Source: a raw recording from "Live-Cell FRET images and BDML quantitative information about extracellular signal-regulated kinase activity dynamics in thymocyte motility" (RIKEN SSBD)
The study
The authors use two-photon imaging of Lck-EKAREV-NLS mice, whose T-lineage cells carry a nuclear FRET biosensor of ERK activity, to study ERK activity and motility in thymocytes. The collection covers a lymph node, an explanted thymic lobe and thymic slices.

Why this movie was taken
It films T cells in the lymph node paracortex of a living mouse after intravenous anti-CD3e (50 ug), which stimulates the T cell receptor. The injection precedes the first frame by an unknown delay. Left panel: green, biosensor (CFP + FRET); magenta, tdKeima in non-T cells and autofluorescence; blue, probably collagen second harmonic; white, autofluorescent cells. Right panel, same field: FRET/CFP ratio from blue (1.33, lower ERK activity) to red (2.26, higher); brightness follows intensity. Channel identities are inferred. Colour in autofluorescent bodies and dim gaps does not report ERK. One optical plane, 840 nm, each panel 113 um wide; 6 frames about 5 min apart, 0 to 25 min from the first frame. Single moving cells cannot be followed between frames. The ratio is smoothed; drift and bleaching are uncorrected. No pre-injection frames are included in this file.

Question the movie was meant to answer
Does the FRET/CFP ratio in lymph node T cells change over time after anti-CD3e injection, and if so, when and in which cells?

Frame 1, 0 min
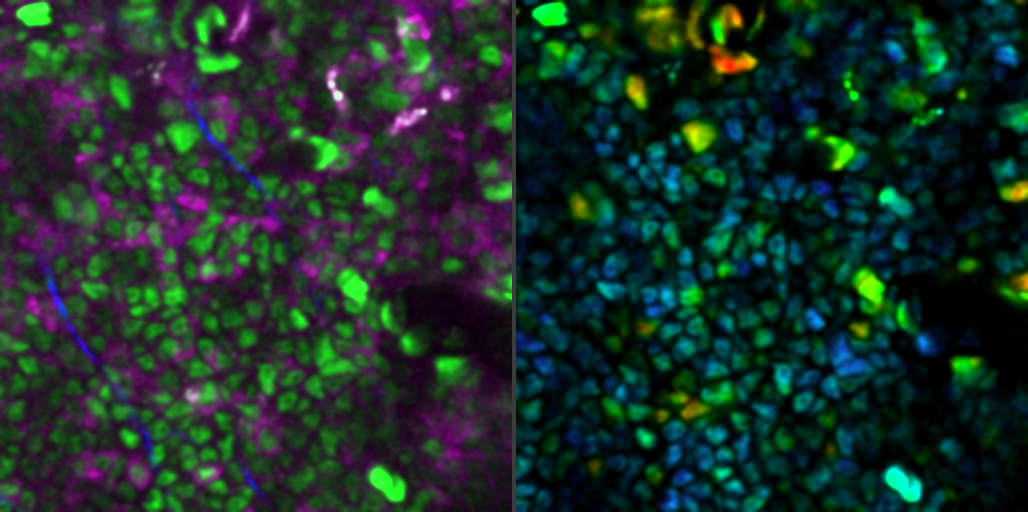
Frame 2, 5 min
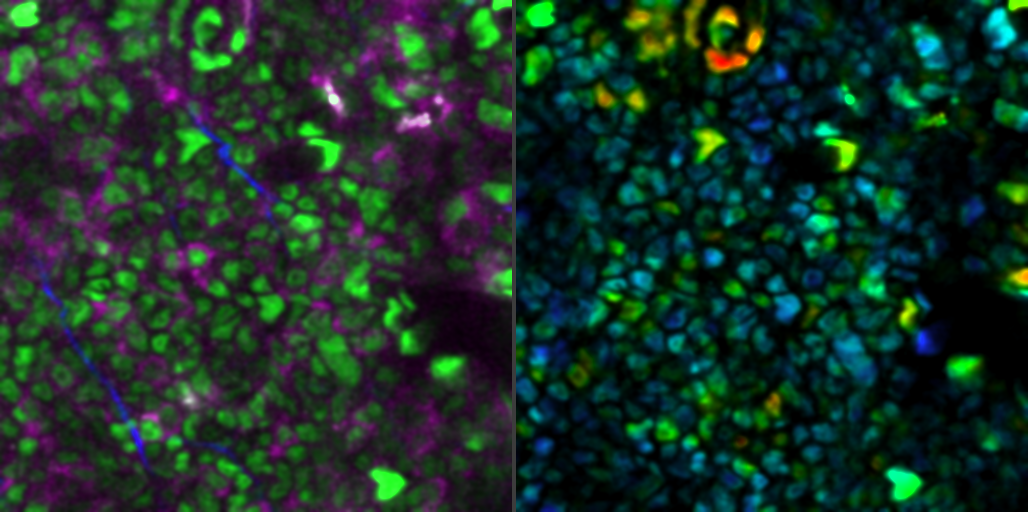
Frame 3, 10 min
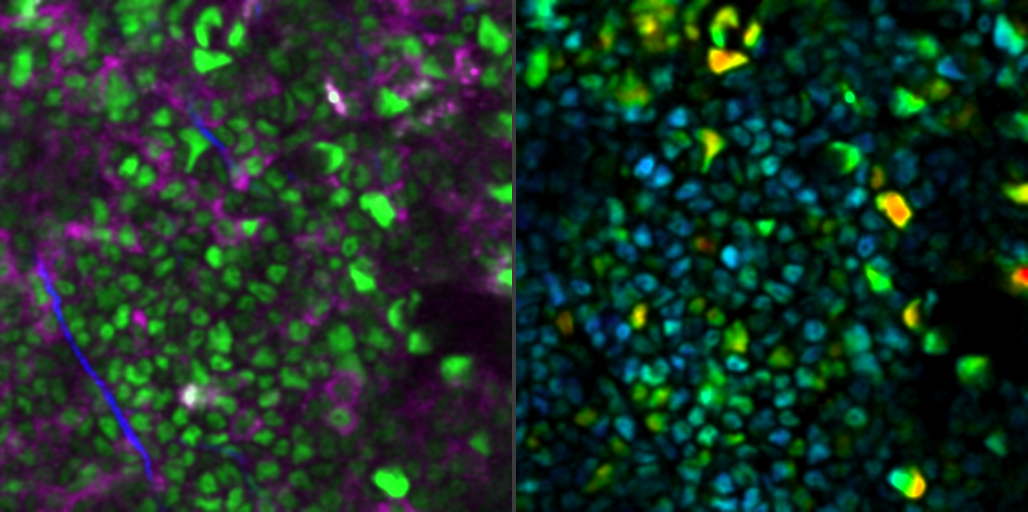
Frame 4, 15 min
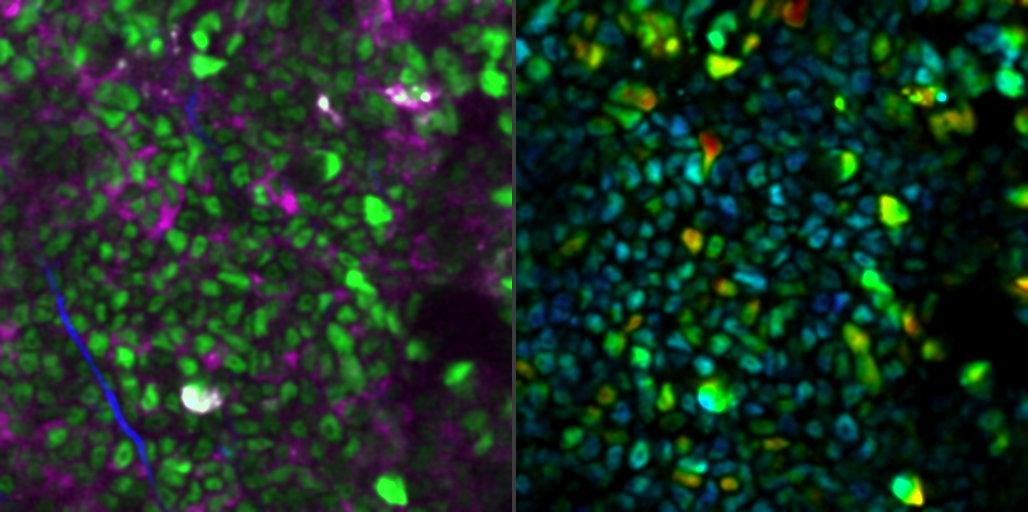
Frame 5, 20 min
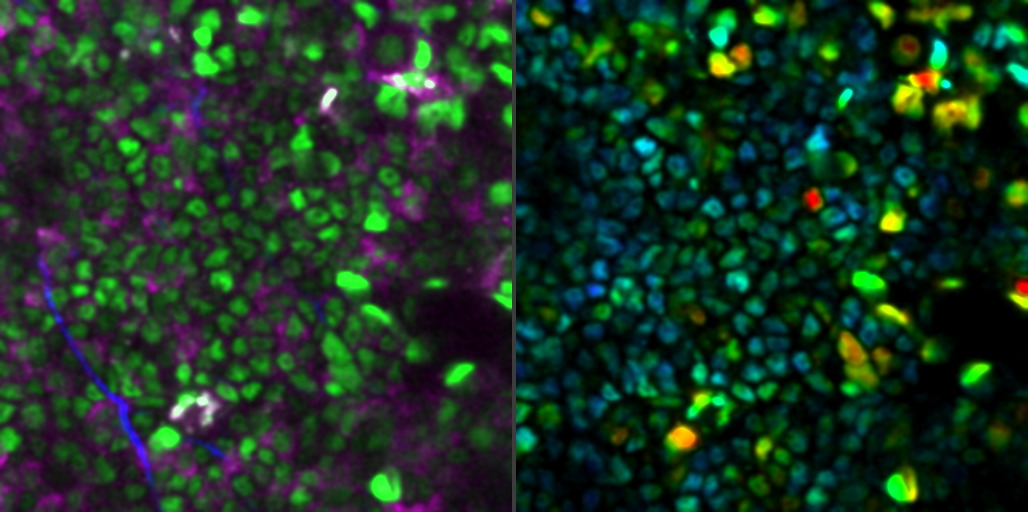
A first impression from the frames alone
A large resident cell pair climbs stepwise from low to very high ERK ratio in one place. Seen: large, pale biosensor-bearing profiles occupy nearly the same spot in all six frames. They read low at 0-10 min, intermediate at 15, high at 20 and higher still at 25 min, while small T-cell nuclei around them are replaced. This is the closest thing in the movie to a single-cell time course, and it rises far more than the small-nucleus median. Cavity-border neighbours stay nearly constant, which argues against uniform drift. Known: graded ERK input can raise EKAREV progressively. Inference: these may be enlarged T cells held in a long contact, or vessel-associated or stromal cells carrying the sensor unexpectedly and responding to cytokines or to T-cell activation. They are dim, so bleed-through or autofluorescence could inflate the ratio.

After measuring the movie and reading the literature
Two large lymph-node nuclei light up together
Beside a dark cavity in one mouse lymph node, two large neighbouring nuclei seen at nearly the same place in six snapshots went together from among the lowest to among the highest readings of an ERK activity sensor in 25 minutes, but one movie without controls cannot prove they were the same two cells, what kind of cell they are, or that the antibody caused it.

Tests that could not be run come first: there is no isotype or pre-injection control, no MEK inhibitor on this pair, no z-stack, no cell marker, no raw channel data and no second movie. Cause, mechanism and cell type are therefore untested, and this is one pair in one movie.

Seen. Left of the dark cavity two adjacent profiles of 22-35 um2, two to three times the median nucleus, appear in 6 of 6 frames. Their ratios climb together, 1.45 to 2.13 and 1.47 to 2.07, never more than 0.10 apart, from about the 7th to the 97-98th percentile. The match survives in pixels 2.9 um from the partner, so the smoothing did not make it. Small nuclei nearby rise only from 1.577 to 1.741, and autofluorescent bodies are flat to 20 min.

How unusual. Of 13 large profiles linked at fixed positions, 3 rise by 0.6 or more, two of them this pair, which alone are also monotonic. Of 113 overlapping grid sites with the pair excluded, 14 rise 0.6, 9 are monotonic and none is both. The pair was chosen after viewing. The claim is limited to these two profiles: ten of 13 rise by less than 0.4.

Against. Frame-to-frame overlap is only 0.22-0.71, residual shifts reach about 2 um per step and shapes change, so different cells or axial drift could contribute. From the first frame CFP falls while FRET stays flat; only from 5 min do they move oppositely. Cavity neighbours are not a constant control: one goes 1.44 to 1.89 to 1.76.

Could processing produce it? The file is a single plane with offset subtraction, smoothing and colour mapping, without averaging over time or z-projection. Smoothing and saturation are excluded. An offset error or contamination equal to about 19-20% of the green signal would be enough and cannot be excluded without raw channels.

Inferred. Same two cells with a real ERK rise about 45%; replacement or z-drift 37%; artefact 13%; a rise unrelated to anti-CD3 5%. Large bright nuclei ring a gap and line cavities, which looks vascular, but the paper found the sensor only in CD3-positive lymphocytes, and the two Lck-Cre papers opened gave no support for endothelial recombination.

Novelty. The nearest paper opened, PMC6277225, already reports that anti-CD3e raises this ratio in T cells and that a MEK inhibitor lowers it. What is left is one pair's matched, graded climb, not found in the passages read or in ten searches.

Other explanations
1. Replacement by other cells or axial drift through the plane (about 37%). For: IoU 0.22-0.71, shape changes, residual shifts of about 2 um, unmeasured z drift, 5 min gaps, and fixed sites can rise 0.6 by turnover (14 of 113). Against: two profiles in every frame with matched, ordered values (0 of 113 sites are both monotonic and up 0.6).
2. Display or optical artefact: background, bleed-through, autofluorescence, selective CFP loss (about 13%). For: over 0-25 min CFP falls with flat FRET; contamination equal to about 19-20% of green would suffice. Against: FRET rises from 5 min, red does not follow, autofluorescent bodies flat to 20 min, local small nuclei rise only 0.16.
3. Real ERK rise not caused by anti-CD3e (laser, surgery, spontaneous pulse): about 5% as a separate entry, untested.
Cell identity under a real rise is open: T-cell doublet or enlarged T cells, versus endothelial or stromal cells with ectopic sensor.

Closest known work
Nearest opened: PMC6277225 (in passages). Same mouse, sensor and stimulus; reports the T-cell population rise and its reversal by a MEK inhibitor. Left as new: only this one pair's matched, graded climb at a fixed place, of unknown cell type.
PMC4337632 (abstract in search results only): ERK activation spreading between neighbouring epidermal cells in living mice; coordinated neighbours, different tissue and trigger.
PMC7383902 (opened, in passages): review of intravital biosensor imaging, including ERK activation in neutrophils adhering to endothelium; nothing on lymph-node T-zone resident cells in those passages.
PMC3462198 (opened, in passages): compares thymus-initiated Cre lines; off-target effects are Cre toxicity in thymocytes; no evidence there for endothelial recombination.
PMC3832804 (opened, in passages): uses pLck-Cre as T-cell specific.
PMC9715433 (abstract only): T and B cells crawl in the perivascular channel of high endothelial venules; no ERK readout.

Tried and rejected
Uniform ratio drift: rejected as sole cause (small nuclei +0.10; autofluorescent bodies flat to 20 min).
Regional optical change: insufficient (local small nuclei +0.16).
Ratio smoothing blending the two: rejected (distal pixels 1.44 to 2.14 and 1.49 to 2.07).
Display saturation: end cores 2.16 and 2.08, below the 2.26 ceiling.
Red bleed-through: not supported.
A broader rise of large profiles: dropped. The share at or above 1.9 reads 17, 10, 15, 12, 31, 30% (39-49 profiles per frame), untested, and only 3 of 13 fixed ones rise 0.6.
Uniqueness of the pair's amplitude: rejected (377,204; 14 of 113 grid sites).
Earlier null of a check included the pair itself; replaced by a check. Its last block failed and was rerun in a check. The truncated random-location output of a check is not used.

